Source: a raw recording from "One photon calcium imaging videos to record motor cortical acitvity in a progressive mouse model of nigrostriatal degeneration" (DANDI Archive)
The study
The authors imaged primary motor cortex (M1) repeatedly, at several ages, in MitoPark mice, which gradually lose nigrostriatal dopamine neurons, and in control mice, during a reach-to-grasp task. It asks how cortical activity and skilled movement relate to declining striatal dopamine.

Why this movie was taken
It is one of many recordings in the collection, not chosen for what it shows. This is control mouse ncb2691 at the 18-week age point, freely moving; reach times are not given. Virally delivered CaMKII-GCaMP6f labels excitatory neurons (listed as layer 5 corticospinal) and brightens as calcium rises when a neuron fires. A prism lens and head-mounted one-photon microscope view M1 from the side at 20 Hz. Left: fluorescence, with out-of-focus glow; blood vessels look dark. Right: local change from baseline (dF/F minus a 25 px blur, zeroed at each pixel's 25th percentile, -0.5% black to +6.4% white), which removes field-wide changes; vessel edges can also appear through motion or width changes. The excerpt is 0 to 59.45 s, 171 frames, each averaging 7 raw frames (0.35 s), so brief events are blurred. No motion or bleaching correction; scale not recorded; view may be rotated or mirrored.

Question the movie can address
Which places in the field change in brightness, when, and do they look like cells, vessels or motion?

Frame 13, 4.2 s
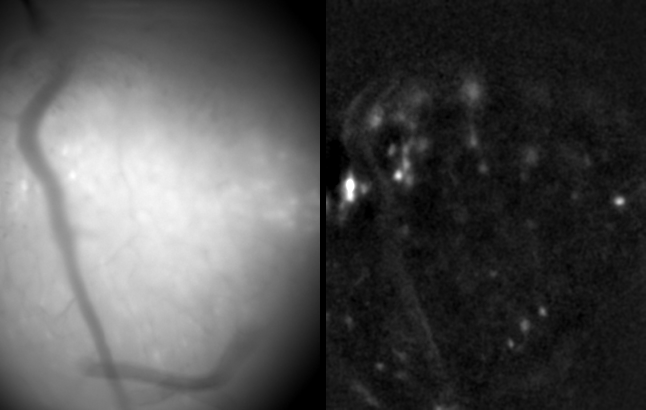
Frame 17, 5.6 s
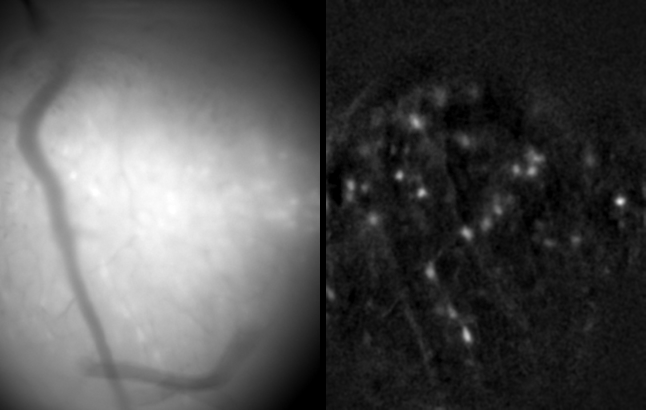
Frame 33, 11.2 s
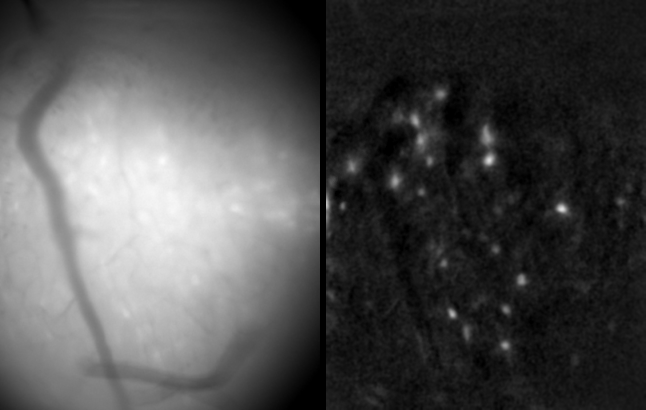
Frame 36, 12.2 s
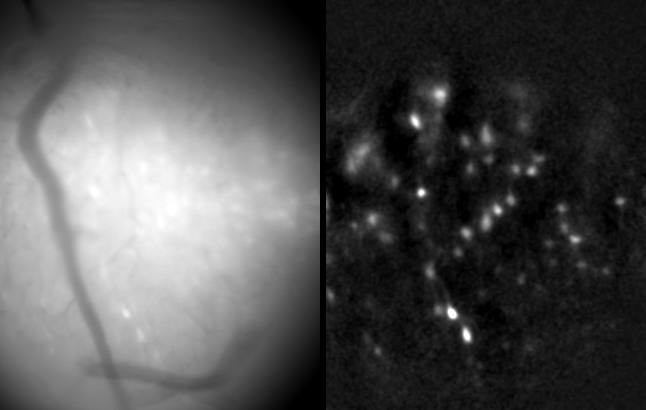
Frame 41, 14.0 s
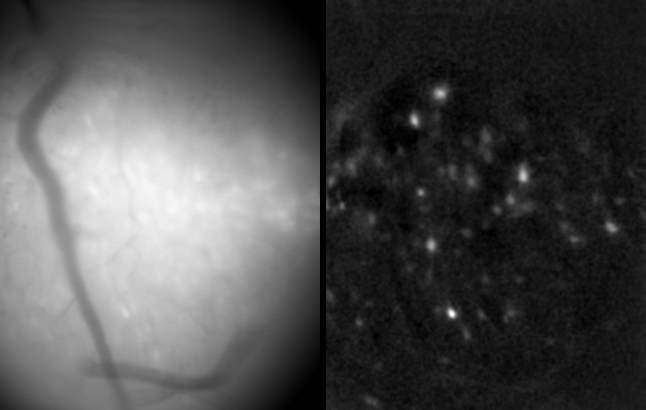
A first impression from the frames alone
A recurring coactive ensemble whose members lie along a nearly straight line. Seen: the same row lights up in four episodes (peaks near 5.6 and 6.6, 9.1, 12.2 and 17.5 s), with spots in the same places, then stays silent as a group after about 20 s. The notes explain the coactivity by shared input but not the geometry: at 12.2 s the spots form a fairly evenly spaced, almost straight chain. Inference: candidates are a clonal or columnar file of layer 5 cells, cells aligned along a fibre bundle or unseen vessel, an edge of viral labelling, or several segments of one neurite. Other cells stay in focus after 20 s, so focus loss alone does not easily explain the silence, though local tilt could.

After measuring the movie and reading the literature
Co-active motor cortex cells partly in a row
In one mouse, a scattered set of about 20 to 28 spots, most likely motor cortex nerve cells, lit up together in four bouts over 15 seconds and then fell quiet; four of them form a short, nearly straight row, and whether that row is more than chance depends on how the test is set.

What could not be tested comes first: reach times, cell identity, the full session, demixing of raw frames and the same cells at 20 weeks are all out of reach, and the straightness test gave mixed results.

The first reader saw a diagonal row in the motor cortex of a control mouse flash together four times, then stop. The core is real. Four of four row sites rise in four of four episodes, with mean correlation 0.90 against a shift-null 99.9th percentile of 0.59. They show calcium-like rises and decays, are present in the unprocessed fluorescence, and do not follow image shift. The rest of the described row is looser: r5 misses one episode, all three far-cluster spots miss the 9.1 s one, and r6 is weakly coupled early on.

The silence is not loss of focus. Sharpness is constant and other units beside the row light up later; 35 of 122 early-active units fall silent in the same way. It covers only the remaining 39 s of a 60 s excerpt.

The spots act as separate sources, because one cannot be predicted from another within noise. That argues against one neurite without excluding it. That they are cell bodies is inferred.

The row belongs to a scattered set of 20-28 sites. A site 103 px away correlates with the row at 0.84-0.96, as well as the row does with itself. Four members are straight within 1.4 px. Searching all co-active groups, straightness beats shuffled positions in 9 of 12 settings at p at or below 0.04, but only 4 of 12 below 0.05 when local density is kept. Projection of cells at different depths onto one plane could also produce an apparent line. None of five other movies gave a credible straight cell group, though three had few large groups to test.

A radial file is disfavoured: the row lies about 65 degrees from the mean long axis of the spots, though lens aberration may shape that axis. A small vessel roughly continues the row's lower end. Five of 12 local members lie within 11 px of it against 13 of 102 others, but other distances are not significant and r1-r3 are 25-55 px away.

The best account is a distributed ensemble with shared drive, aligned in part by chance. Layer 5B work already describes spatially intermingled activity (PMC9620742); the source paper clusters cells by timing, with no spatial analysis found in the passages read. Only the file of four cells would be new, and it is not established.

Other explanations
1. Real alignment (laminar or fibre-aligned cells sharing input), about 13%. For: the p values above; row axis 142 deg against mean spot elongation 74-76 deg (66 in the lower field). Against: 1 ensemble in 1 of 6 movies; setting-dependent.

2. Cells along a small vessel, about 8%. For: r4 and r6 lie 4 and 1 px from the traced vessel, lo1 1 px; branch axis 135 deg vs row 137-142. Within 11 px, 5 of 12 local ensemble units vs 13 of 102 others (p 0.022). Against: at 6, 8 and 15 px p 0.20, 0.11, 0.16; median distances 27 vs 37 px, p 0.22 (four thresholds, uncorrected). r1-r3 lie 25-55 px from the traced vessel and no dark line runs under them. Vessel brightening follows lateral image shift (r -0.83, -0.72) and precedes 2 of 4 episodes (winding p 0.18, branch 0.07, lower 0.03).

3. Clonal or radial file, about 2%. Against: row is about 65 deg from the elongation axis; that axis being apical is inferred and lens aberration may shape it.

4. One neurite, about 3%. Against: independent amplitudes, compact 7-10 px profiles (but r3 is 15 px long, and a thin line joins lo1 toward r6, coinciding with the vessel trace), equal coupling to distant sites. Not excluded without better optics.

5. Viral-label edge, about 1%: active units lie on both sides.

6. Motion, focus or display artefact, about 1%.

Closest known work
Nearest: PMC9620742 (opened, passages). Mouse motor cortex layer 5B PT and IT neurons: task signals spatially intermingled, no correlation with pairwise distance. Same: distributed layer 5 activity without distance dependence, as field-wide here. Differs: two-photon from above, head-fixed lever task, no line test seen. Left as new: only the linear arrangement of 4 members, which is not established.

PMC6757377 (opened, passages): corticospinal neurons in slices form synchronous ensembles by spinal target, unrelated to distance. Differs: slice, spinal target known.

PMC13252005 (source, opened): timing clusters and synchrony; no geometry found.

PMC10771605 (opened): review, only a passing mention of a repeating lattice; not informative.

PMC8376248 and PMC7162653 (abstracts only): ensemble stability in visual cortex; connections in clones.

Searches for primary layer 5 microcolumn or lattice papers did not return them, so that comparison is missing.

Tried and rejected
Vessel brightening as trigger: follows image shift, absent before 2 of 4 episodes. Vessel proximity: a check counted 1 of 12 within 6 px, but its trace had gaps; with gaps bridged it is 2 of 12, and one of four thresholds is significant, so it is weakened, not rejected. Focus loss after 20 s: rejected. Single neurite: disfavoured. 20-week recurrence: registration ambiguous. Positive control: the line test flags vessel edges in two movies. The 'global p 0.000' of a check was not robust. A check failed partway and was rerun as a check.

Raw-data handling: 7-frame averaging (0.35 s) can hide firing order and inflate synchrony; one-photon projection can put cells from different depths on one apparent line, untested; the excerpt is 1,197 of 24,894 raw frames (4.8%), so 'stays silent' covers 39 s only. The background subtraction cannot create the spots, since they are in the left panel.

